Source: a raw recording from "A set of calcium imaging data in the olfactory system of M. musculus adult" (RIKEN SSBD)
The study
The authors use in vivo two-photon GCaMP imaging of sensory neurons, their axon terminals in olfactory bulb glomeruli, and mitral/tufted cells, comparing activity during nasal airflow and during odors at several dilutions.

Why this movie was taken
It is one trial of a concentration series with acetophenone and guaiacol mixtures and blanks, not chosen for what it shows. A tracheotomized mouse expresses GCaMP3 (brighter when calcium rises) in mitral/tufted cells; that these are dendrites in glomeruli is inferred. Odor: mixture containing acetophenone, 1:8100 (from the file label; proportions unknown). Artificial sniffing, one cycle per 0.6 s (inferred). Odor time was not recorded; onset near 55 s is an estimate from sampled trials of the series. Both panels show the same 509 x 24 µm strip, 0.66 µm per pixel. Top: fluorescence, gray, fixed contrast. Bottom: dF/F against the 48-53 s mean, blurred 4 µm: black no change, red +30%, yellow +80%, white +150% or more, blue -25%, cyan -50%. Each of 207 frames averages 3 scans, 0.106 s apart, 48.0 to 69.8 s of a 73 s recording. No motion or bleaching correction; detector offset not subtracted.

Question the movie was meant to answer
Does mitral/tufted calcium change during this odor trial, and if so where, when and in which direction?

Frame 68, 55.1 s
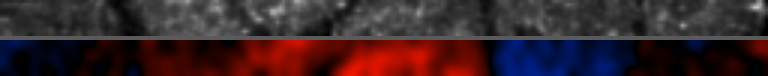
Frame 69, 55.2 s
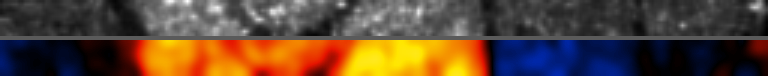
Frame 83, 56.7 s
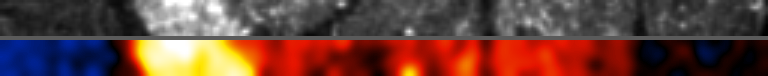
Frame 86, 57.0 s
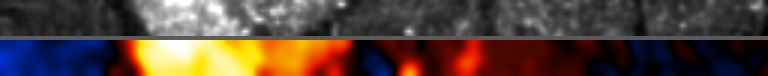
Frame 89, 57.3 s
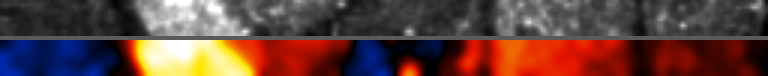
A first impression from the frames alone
The most strongly excited glomerulus answers about one sniff, then is suppressed well past the presumed end of odor. The frames show its tufts reaching about +140% near 55.6 s, falling smoothly to baseline by about 57.0 s, then staying 10-17% below baseline until about 68.3 s while its neighbors keep bursting. Excitation-to-suppression sequences are known in mitral/tufted cells, but a whole glomerulus's tufts moving from the trial's largest response to suppression lasting about 12 s is striking. Intraglomerular inhibition, presynaptic GABA-B/D2 block of release, or receptor-neuron adaptation or depolarization block at a high-affinity glomerulus are all inferences. The last predicts that the reversal disappears at lower concentration.

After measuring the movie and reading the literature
Strongest glomerulus fires briefly, then goes silent
In one mouse, the smell-processing unit with the biggest response to an odor answered for about two sniffs, then fell below its resting level and stopped following the airflow until a few seconds after the odor apparently ended, in all four odor trials opened and not in the single blank.

What cannot be tested comes first. This dataset has no receptor-terminal or glutamate imaging of this glomerulus, no drugs and no clean dilution series, so the cause is open. It is one glomerulus in one mouse, with one trial per label.

What is seen is firm. In 4 of 4 odor trials this glomerulus gives the largest peak in the strip, then falls below baseline and stops following the artificial sniffs; in 1 of 1 blank it does neither. In the 1:8100 trial it rises at 55.1 s, peaks at 55.6 s at +139% on the movie's scale, crosses baseline at 57.6 s, and reaches about -15 to -16% at 62-67 s. The drive fills about two sniffs rather than one. Sniff ripple stays below a quarter of baseline for 8.2-8.6 s in each odor trial and 0 s in the blank. Half recovery comes about 4.5-8 s after the apparent odor end.

Image processing is unlikely to have produced it: the raw-like gray panel agrees, neighbors in the same averaged frames keep the rhythm, and there is no shift that explains it. Some late dimming in the main trial is shared by other areas, so its depth there is partly uncertain; the lost ripple is not.

The best single explanation, at about 42%, is that strong drive exhausts the sensory input, by adaptation or depolarization block, so odor and airflow both fail. The 1:8100 trial supports it: partial sniff following during odor vanishes when odor ends. Several results count against it. Peaks at 1:100 and 1:8100 are alike and the nominally weakest trial recovers last. G2 peaks at 270% in one trial without going silent. G1 loses its ripple in 4 of 4 odor trials with no excitation before, so inhibition alone can do this. G5 in one trial and the 'between' glomerulus show shorter dips around or after odor end, so the event is graded rather than unique. Inhibition within the glomerulus (30%) is not excluded. Lateral inhibition (15%) fits poorly, because G1 recovers at odor end and this glomerulus does not, but unseen glomeruli may act.

The kind of event is known. The nearest paper opened, Moran et al. (PMC8059884), shows input that adapts strongly at higher concentration and is biphasic in 26 of 748 pairs, often with output suppression matched by falling glutamate. Storace and Cohen (PMC8474650) saw output reversals between pulses. What is left is only the long, airflow-unresponsive silence after odor in one glomerulus. The source paper could not be read, and may already plot it in Figure 6/S6, judging from the file name.

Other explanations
1. Intraglomerular inhibition (GABA-A on external tufted/M-T cells, GABA-B/D2 on terminals), about 30%. For: would be confined to the strongly driven glomerulus; blocking postsynaptic glutamate receptors reduces adaptation of glutamate input (PMC8578712). Against: must last 4.5-8 s after odor without visible excitation; suppressive M/T responses persist under GABA-B block. Not excluded.
2. Lateral inhibition, about 15%. For: G1 is suppressed and loses ripple during odor in 4 of 4, so such inhibition probably exists in this field. Against: G1 recovers at odor end while G3 does not; in Acp100 G4/G5 excitation ends by 62 s but G3 half-recovers at 66.95 s; in Acp8100 G3 deepens after odor. Glomeruli outside the strip are unseen.
3. M/T-intrinsic after-hyperpolarization, about 9%. For: G5 in Acp100 (204% peak) also goes below baseline and loses ripple for 2.0 s around odor end, and 'between' dips for about 1 s after odor. Against: more than 8 s is long; G2 is spared.
4. Artefact, about 2%. Drift may add to late dimming in the main trial, but cannot abolish the ripple locally.
5. Receptor inhibition by a mixture component, about 2%. Against: large excitation precedes it and it outlasts odor.

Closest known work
NEAREST OPENED: PMC8059884, Moran et al. 2021, glutamate onto M/T dendrites. Same: sniff-following input becomes strongly adapting at higher concentration; 3.5% (26/748) of glomerulus-odor pairs are biphasic; overt M/T suppression often comes with glutamate below baseline. Differs: suppression scored only to 0.5 s after odor; passages read do not describe loss of airflow locking for seconds afterwards. That duration and ripple loss are all that is left as possibly new.
PMC8474650 (opened), Storace and Cohen 2021: M/T output adapts more than input; 18/500 output measurements reverse polarity, typically a slow rise to the first pulse and suppression to later ones. Differs: reversal between pulses, not within one presentation.
PMC11908152 (opened): sensitive M/T glomeruli respond less at high concentration; stated not to be rapid adaptation.
PMC8578712 (opened): drugs reduce adaptation of glutamate input; M/T suppression persists under GABA-B block.
PMC4585128 (opened): habituation after 30 s of odor, attributed to reduced peripheral input; lasts minutes.
PMC3610170 (opened): M/T imaging, anesthetized versus awake; passages read show no such silence.
PMC6666444, Lecoq et al. 2009: not in the open collection; title seen only in citations, possibly the closest mechanism. PMC5890244: abstract only.

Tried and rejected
Could the processing have made it? Averaging 3 scans (0.106 s) cannot hide a 0.6 s rhythm still seen in neighbors of the same frames; the 4 µm blur mixes edges only, and the gray panel shows the same result. dF/F uses a pre-odor baseline, so a drifting baseline can add to late dimming, and display black level sets the percentages. The 48-69.8 s excerpt truncates recovery in the main trial. Motion: best shift 0 px in all windows, 0.93-0.95 late, except 1 px in Acp100's last window. No repeated frames. Gray saturation in G3 at the peak: 0.05% in the main trial, 0.2% Acp100, 2.4% Gua900, 4.3% Gua2700, so Gua peaks are slightly underestimated.
Came out against: 'one sniff' (about two); uniqueness of ripple loss (G1, G5); strong burst as sufficient (G2); dose dependence.
Inconclusive: indicator clearance; G1 fall tau 0.25-0.82 s.
Not runnable: Mouse2_4, terminals, drugs. Last two searches refused, so 'not found' is limited.

